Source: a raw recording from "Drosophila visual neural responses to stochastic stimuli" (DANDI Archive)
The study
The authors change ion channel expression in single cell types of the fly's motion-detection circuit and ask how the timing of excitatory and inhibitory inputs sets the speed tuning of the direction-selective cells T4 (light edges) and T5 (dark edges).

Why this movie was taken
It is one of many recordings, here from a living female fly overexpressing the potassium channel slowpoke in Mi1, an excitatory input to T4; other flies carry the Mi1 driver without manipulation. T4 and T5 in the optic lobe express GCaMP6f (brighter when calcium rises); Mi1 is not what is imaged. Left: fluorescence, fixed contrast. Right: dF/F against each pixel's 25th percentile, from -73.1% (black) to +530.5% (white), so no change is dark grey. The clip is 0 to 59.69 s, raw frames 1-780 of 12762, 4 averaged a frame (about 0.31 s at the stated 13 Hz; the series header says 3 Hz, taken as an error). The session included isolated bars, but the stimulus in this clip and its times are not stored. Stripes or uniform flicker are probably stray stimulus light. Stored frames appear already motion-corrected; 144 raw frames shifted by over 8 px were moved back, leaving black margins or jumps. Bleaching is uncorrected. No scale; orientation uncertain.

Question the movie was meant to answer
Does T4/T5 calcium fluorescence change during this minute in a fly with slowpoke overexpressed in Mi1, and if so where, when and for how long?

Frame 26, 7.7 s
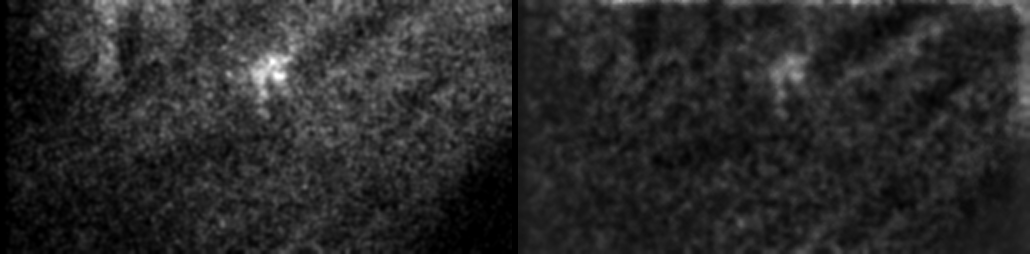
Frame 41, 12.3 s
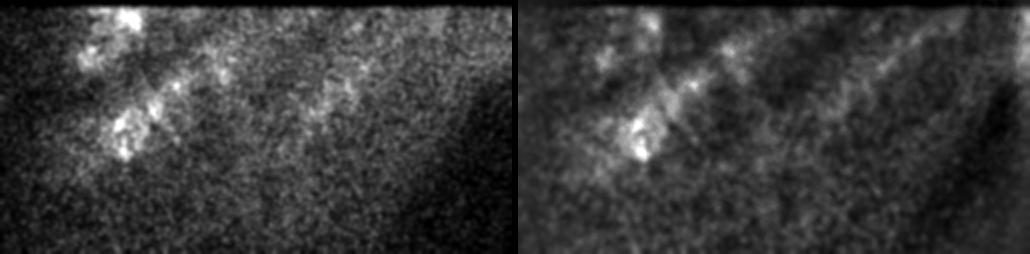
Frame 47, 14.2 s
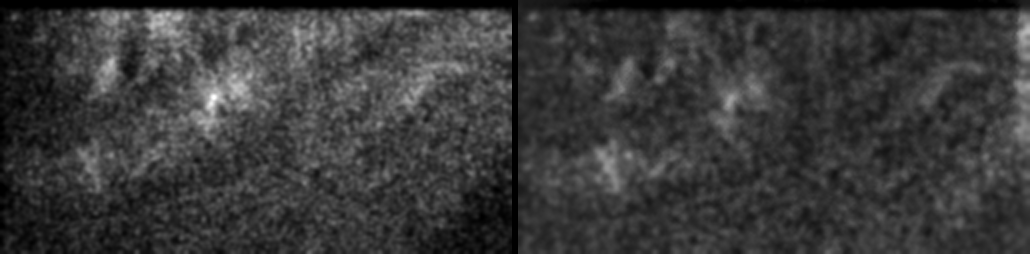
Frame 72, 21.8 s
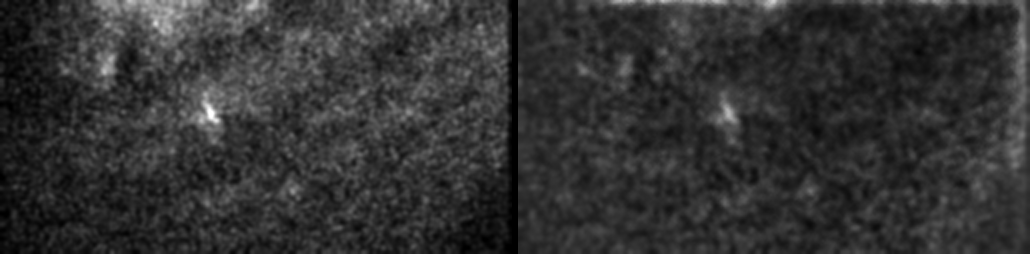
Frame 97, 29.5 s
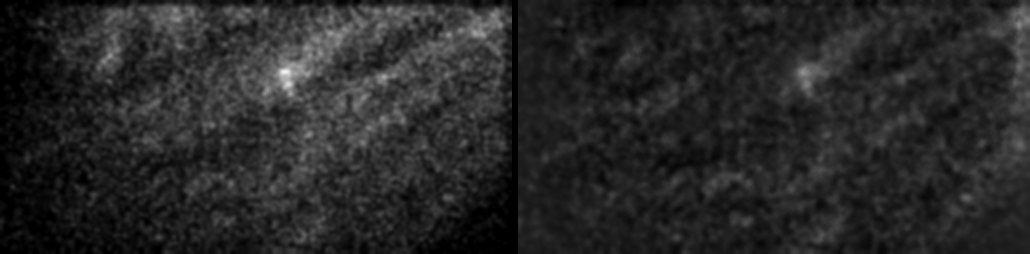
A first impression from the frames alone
Activity patterns seem to repeat about every 24 s (about 77-78 averaged frames). Seen in the contact sheets: several distinct patterns have a look-alike about 24 s later. A compact band site with a streak toward the far end appears at 33.8 and 57.8 s, with related far-band activity at 10.2 s. A beaded row in the near half of the band appears at 12.3 and 36.0 s. The parallel strip is bright with a quiet band at 27.1 and 51.1 s. Several strips are broadly raised at 25.5 s and more weakly at 49.2 s. The notes treat these as separate events. Inference: a fixed stimulus sequence may be cycling, which would recover some of the missing stimulus timing and would strengthen the 36.0 s row, which the notes doubted. The clip holds only two to two and a half cycles, the pairs were chosen by eye, and some pairs share a brain position, so coincidence or focus could explain part of it.

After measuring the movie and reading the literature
Fly motion-cell activity follows a repeating visual sequence
In the first minute of recording, activity in fly motion-detecting cells partly resembles itself about 24 seconds later in five of six flies and follows a timetable shared between flies, as expected if all were shown the same programmed stimuli, although 24 seconds is probably not the full cycle.

T4 and T5 cells answer moving light and dark edges, and their processes map visual space. If flies are shown one programme from the start of recording, activity should recur at fixed intervals and in step between animals. The decisive tests, the full recordings and the stimulus log, could not be run. Within the first minute the evidence fits a shared programme, but probably not a simple 24 s loop.

In the main fly, pattern similarity is highest, among separations of 20-140 frames, at 77-80 frames, about 24 s. It stays highest after displaced frames are removed and after the neighbourhoods of the hand-picked pairs are removed. Three of five pairs hold; 12.3/36.0 s shares a brain displacement and 25.5/49.2 s is weak. One of six blocks of the sequence shows no repeat.

The same separation is top in five of six flies, three with slowpoke and two controls; the third control moved too much to tell. In six of six flies the similarity pattern is predicted by the other five at zero time shift better than at any of 176 shifts, with average lag structure removed. Those tests share data. Taken singly, 9 of 15 fly pairs agree, and main agrees with only two of five flies. Displacement recurs at this lag in one fly (other3), so motion may contribute there.

Three flies show what is repeating. A bright zone travels along the tissue one way at about frames 40-48 and 79-88 and back at 108-118 and 150-158. Same-direction sweeps are 39.5-40 frames apart, about 12 s. At 12 tested positions 78 frames away, none has a same-direction copy. Main does not resolve these sweeps. I infer a sequence longer than 24 s with related stimuli 12 and 24 s apart. A cycle near 158 frames (48.6 s) is suggested by similarity but rests on at most 37 overlapping frames and is weak in main. Edge polarity and the stimulus itself are untested.

Averaging four frames or excerpting cannot produce a recurrence common to several flies; motion correction could inflate the 36.0 s pair.

So the first reader's central idea, a fixed sequence from which timing can be recovered, is supported; that it cycles every 24 s probably is not; the 36.0 s row gains little. The source paper was not readable. The nearest paper opened starts T4/T5 recordings with edges in four directions, and another classes cells by light and dark edges, so stimulus-locked activity is expected. The use is practical. In the full recording, an opening sequence should end or change when the main stimulus begins.

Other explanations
(a) Coincidence from hand-picked pairs, 3%. For: 84-161 weak, 34-189 poor. Against: the peak stays rank 1 with the named pairs removed, and 4 other flies share it.
(b) Recurring brain motion or focus, 5% for the whole effect; about 40% as contributor to 41-118. For: in other3 displacement similarity is itself rank 2 of 121 at lags 77-80, and the registration score correlates with itself at lag 158 in several flies (main 0.73, other2 0.87); that score also depends on activity, and motion could be stimulus-locked. Against: displacement ranks 42-63 in the other five; masking strengthens the peak in main.
(c) True 24 s cycle, 17%. For: top lag in 5 of 6 flies; blocks 2, 3, 5, 6 positive in 6 of 6. Against: pooled block 1 is 0.01 and block 4 is 0.05; 0 of 12 sweep copies in three flies. Adaptation or unlogged trial differences could hide a copy.
(d) Stray stimulus light, 3%. For: dim pixels follow bright ones, r 0.47-0.91, though scatter gives that too. Against: uniform brightness is removed; responses are local, layered and travelling.
(e) Intrinsic rhythm, 1%. Against: common phase from recording onset.
(f) Slowpoke effect, 1%. The recurrence is also in 2 of 3 driver controls.
(g) Processing: 4-frame averaging, 1 px smoothing and the 780-frame excerpt cannot create a 78-frame recurrence shared between flies. They can blur fast events, and the excerpt prevents a cycle test. Motion correction and re-shifting could inflate 41-118.
For 41-118, opposite sweeps crossing one place is also possible; forward/reversed scores are mixed (main 0.20/0.06; others 0.20/0.22, 0.29/0.17, 0.15/0.38, 0.14/0.06, 0.13/0.17), so undecided.

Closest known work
PMC13211874 (opened by passages) is nearest: T4/T5 recordings always started with ON and OFF edges moving in four directions, used for automated region selection. Same: cells and an opening multi-direction sequence. Differs: another study, 20 deg/s edges, no statement of a 24 or 48 s recurrence in the passages read.
PMC10522332 (opened by passages): two-photon T4/T5 imaging at 6-13 Hz, 930 nm, three screens over 270 degrees, regions classed by light versus dark edges, filters against stimulus leak. Differs: no block timing, isolated bars or slowpoke in the passages read.
PMC5582866 (not opened, abstract only): subtypes tuned to four cardinal directions.
PMC9474608: not available.
Left as new: only the inferred timetable of these files, not a biological result.

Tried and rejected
Circular-shift null on the lag-77 match: some shifts compared frames with themselves. Wrapped-shift matrix nulls of checks: replaced by the lag-preserving null of a check. Cross-fly mean traces: agree near zero lag in part, but other6 correlates negatively with other4 and other5 (-0.15, -0.17) and main has focus jumps. Pairwise fly comparison: 6 of 15 pairs do not pass. Sweep line fit: fails in main, weak in other3 and other6. Dim-pixel light check does not discriminate. 13 Hz versus 3 Hz is not settled: 312 raw frames is 24.0 s or 104 s; the rounder number only mildly favours 13 Hz. Not possible here: full recordings, stimulus log, source Methods. Literature searches found nothing closer; the last was refused, quota spent.

